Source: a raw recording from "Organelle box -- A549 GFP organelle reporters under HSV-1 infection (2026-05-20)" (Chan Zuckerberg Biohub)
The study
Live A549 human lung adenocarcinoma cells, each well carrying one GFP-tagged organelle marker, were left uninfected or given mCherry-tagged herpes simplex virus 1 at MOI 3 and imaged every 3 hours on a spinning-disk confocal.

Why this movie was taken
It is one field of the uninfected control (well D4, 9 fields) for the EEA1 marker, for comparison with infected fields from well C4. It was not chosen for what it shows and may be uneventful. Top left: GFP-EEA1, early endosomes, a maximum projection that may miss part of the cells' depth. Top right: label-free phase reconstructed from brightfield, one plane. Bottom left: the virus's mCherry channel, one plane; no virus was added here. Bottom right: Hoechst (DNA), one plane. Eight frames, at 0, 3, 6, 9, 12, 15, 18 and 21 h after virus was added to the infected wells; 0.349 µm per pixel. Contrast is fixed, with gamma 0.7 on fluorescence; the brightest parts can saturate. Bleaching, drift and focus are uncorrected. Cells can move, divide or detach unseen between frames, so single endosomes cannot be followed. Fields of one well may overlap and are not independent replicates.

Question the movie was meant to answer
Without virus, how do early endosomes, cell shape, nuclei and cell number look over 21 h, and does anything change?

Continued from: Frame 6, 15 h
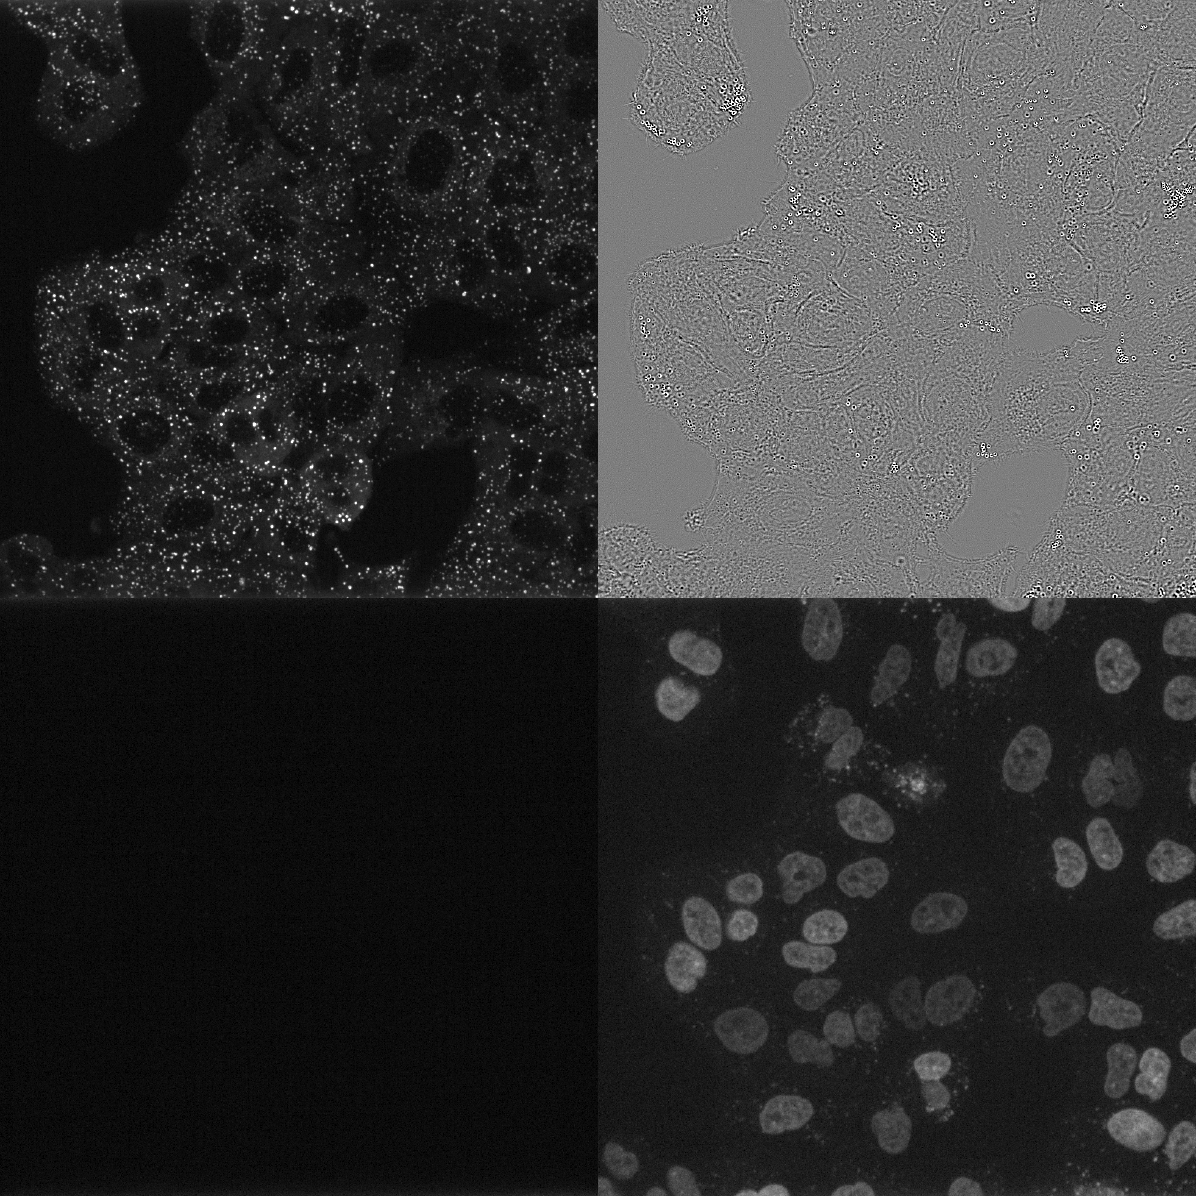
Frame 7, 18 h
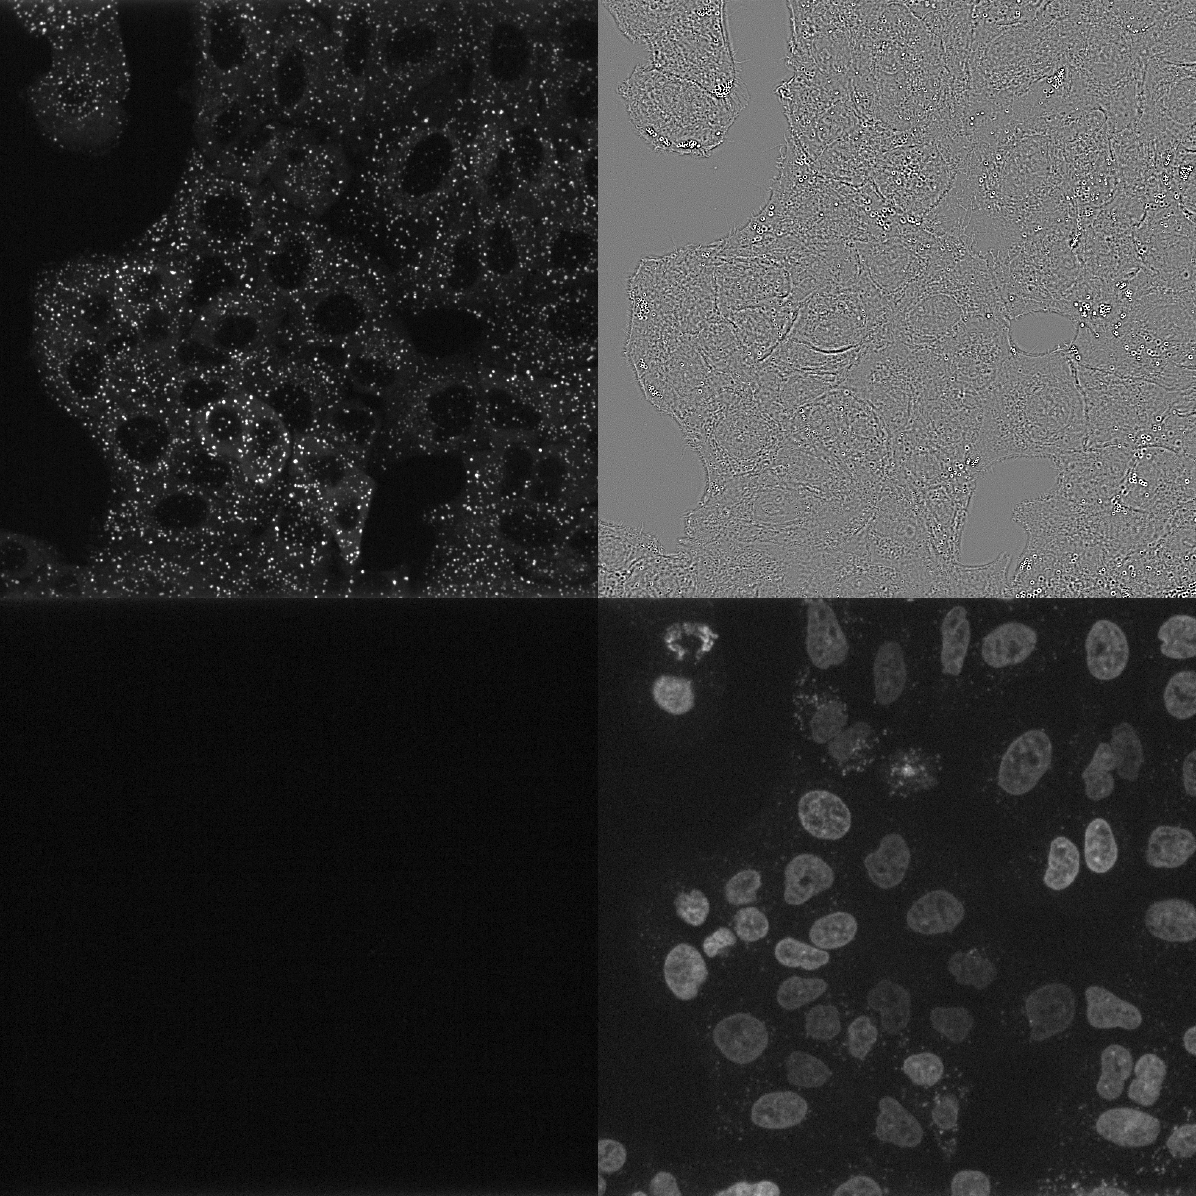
The A549 cells are still entering mitosis at 18 h, so uninfected proliferation has not stopped. In the separate upper-left group, a cell with an oval, indented nucleus at 15 h now holds condensed chromosomes in an open ring. This is probably a prometaphase rosette seen along the spindle axis. Its EEA1 puncta persist, but the dark nuclear shadow is gone, consistent with nuclear envelope breakdown.

A large nucleus at the island's left side has given way to two small, irregular, dense ones, probably recent daughters. Near the centre, another has probably become the two separated dim nuclei.

By the lower gap, the two nuclei have moved apart and one occupies a tapered, EEA1-rich cell, favouring two daughters over a binucleate cell. Two adjacent compact cells nearby, probably the daughters of the EEA1-bright central cell, hold bright EEA1 puncta around their nuclei, possibly reflecting inherited reporter level, crowding or thickness. Elsewhere the early endosomes stay dispersed. Neighbouring cells have narrowed the central gap again and reduced the lower gap by more than a third, and no viral signal appears.

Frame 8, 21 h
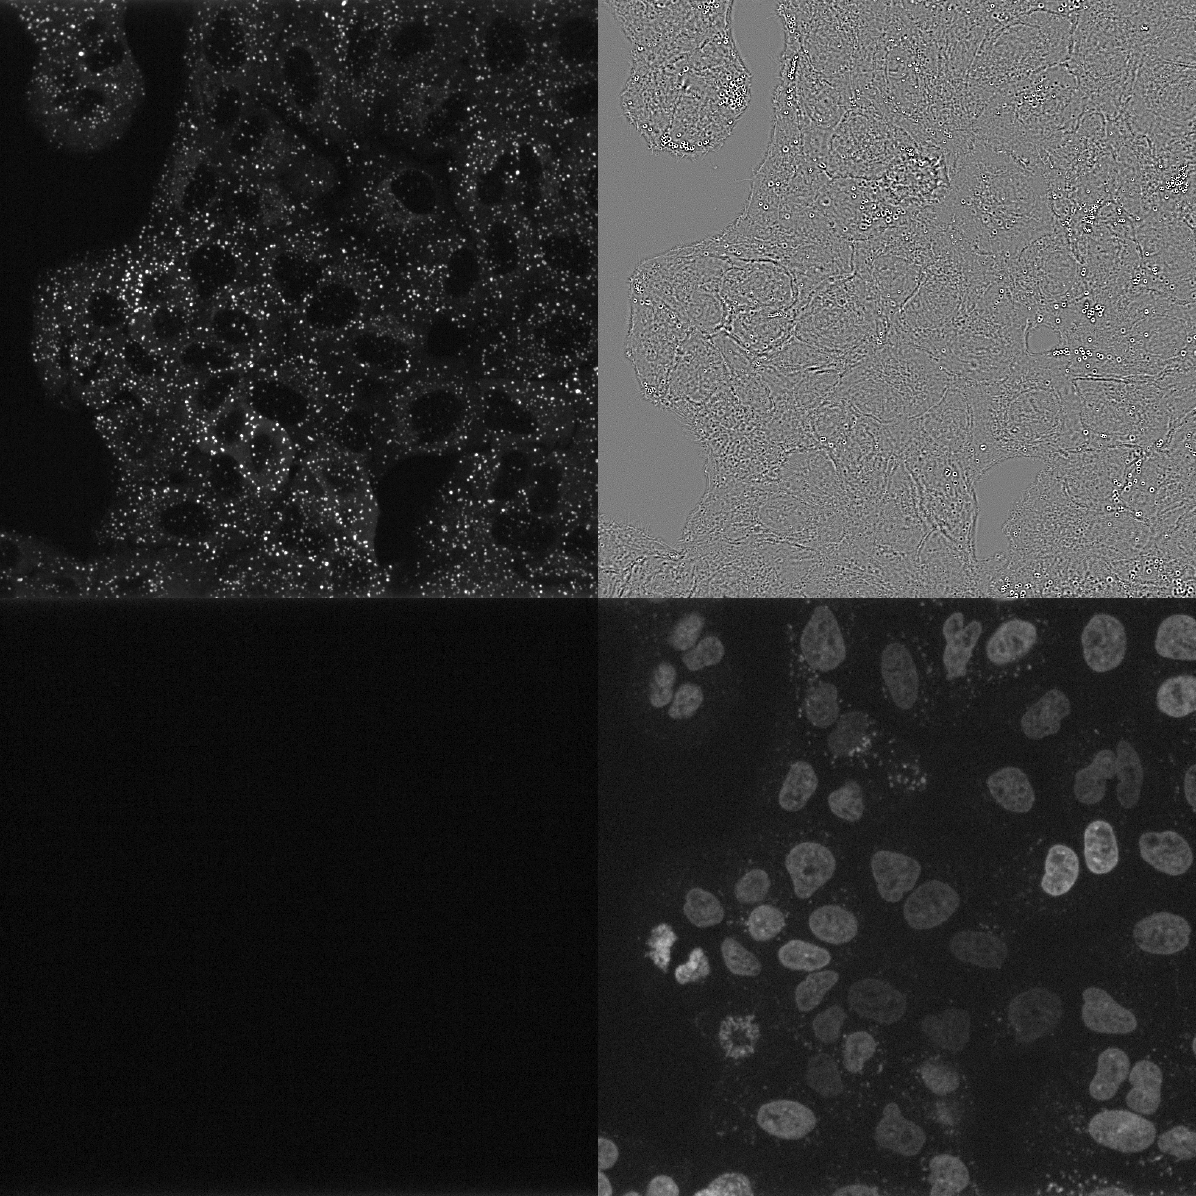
The A549 cells are still dividing at 21 h. In the upper-left group, the prometaphase rosette and its interphase neighbour have given way to four small nuclei, so both cells probably divided and the rosette did not arrest. Two larger nuclei within the island have each become a separated pair. At its left margin, another has become two dense, irregular masses, probably in telophase or just past it; the small daughters beside them have smoothed and enlarged as their nuclei re-expand. Below, a round nucleus now forms a chromosome ring and its EEA1 shadow has faded, indicating a new prometaphase.

Neighbouring cells have nearly closed the central gap, leaving a small rounded opening, and the lower gap has lost almost half its area since 18 h. One speck-rich cell has become a rough, granular patch without a clear nucleus, so stress, overlap or an out-of-plane nucleus are possible.

Early endosomes remain dispersed, with brighter local clusters, and no viral signal appears. Without virus, this field shows continued proliferation and spreading without population-wide endosome reorganisation.

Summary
A549 cells internalise membrane and fluid into early endosomes; in other work, EEA1 tethers endosomal vesicles for fusion. Here, GFP-EEA1 marked dispersed puncta over a faint cytosolic pool from 0 to 21 h, while the cells divided and spread. Three cells were in or just past mitosis at 3 h, and their daughters had re-spread by 6 h. Further mitoses appeared at 9, 12, 18 and 21 h, and new nuclear pairs at most intervals point to divisions completed between frames. EEA1 puncta persisted in rounded mitotic cells and in daughters, so the endosome population survived division.

One cell with clumped DNA and blebs looked unhealthy at 9 h; flat cells occupied its site by 12 h, although unseen detachment remains possible. The contracted cell by the lower gap had two small nuclei at 9 h that enlarged and separated by 18 h, so it had probably divided. Spreading cells almost completely closed the upper gap by 12 h. They reduced the central gap from about 500 to 20 µm², with a pause at 12–15 h, and the lower gap within the field from about 2,000 to 300 µm².

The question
The movie answers this clearly for broad appearance, but only partly for rates and endosome dynamics. Without virus, early endosomes stay punctate and dispersed, with brighter local clusters (0, 6, 15, 21 h). Their density is nearly constant, about 54–63 detected puncta per 1,000 µm² of cell area, and similarly stable in another field of this well. Cells flatten and fill space, rounding transiently to divide (3, 9, 12 h). Nuclei are mostly oval, with some lobed ones, and shrink into pairs before re-expanding. A rough count of Hoechst-stained nuclei, including cut ones, rises from about 35 at 0 h to nearly 60 at 21 h, although migration contributes. The mCherry channel stays empty. EEA1's cytosolic signal does not dim here, but nuclear Hoechst falls by about half, mostly by 6 h; some undivided nuclei also dim, so bleaching or dye loss may add to dilution by division. One field cannot give well-level rates or a virus effect.

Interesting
1. Matched division timing. Two neighbours in the upper-left group stayed undivided until 18 h, then apparently both divided by 21 h. They may be sisters with an inherited cycle length. Confidence: fairly high for the divisions, low for kinship. Test: lineage tracking with a FUCCI cycle reporter at 5–10 min intervals.

2. Hoechst-positive granules. Specks beside some nuclei share a region with refractile granules without matching them one for one, other granule-rich cells lack them, and one cluster outlasted a clear nucleus (0, 15, 21 h). Detected specks roughly doubled while nuclear Hoechst fell, which fits dye gathering in acidic vesicles; engulfed DNA is an alternative. Lamellar bodies are less likely in dividing cells: long-cultured A549 cells had only lipid droplets at 11 days and lamellar bodies by 21 (PMC5085087). Confidence: moderate for vesicles, low for type. Test: LAMP1 and ABCA3 markers, bafilomycin, and dye-free DNA labelling; LysoTracker also labels lamellar bodies (PMC3840660).

3. Persistent EEA1-bright cells. Two neighbouring bright cells, one central and one at the lower gap, each probably divided by 12 h, and EEA1-bright cells remained in both places at 21 h. High reporter expression may be inherited, or crowding may thicken these cells; the lower-gap cell dimmed as it spread and brightened as it contracted, so thickness contributes. Confidence: low to moderate. Test: z-stacks, lineage tracking and endogenous EEA1 staining.

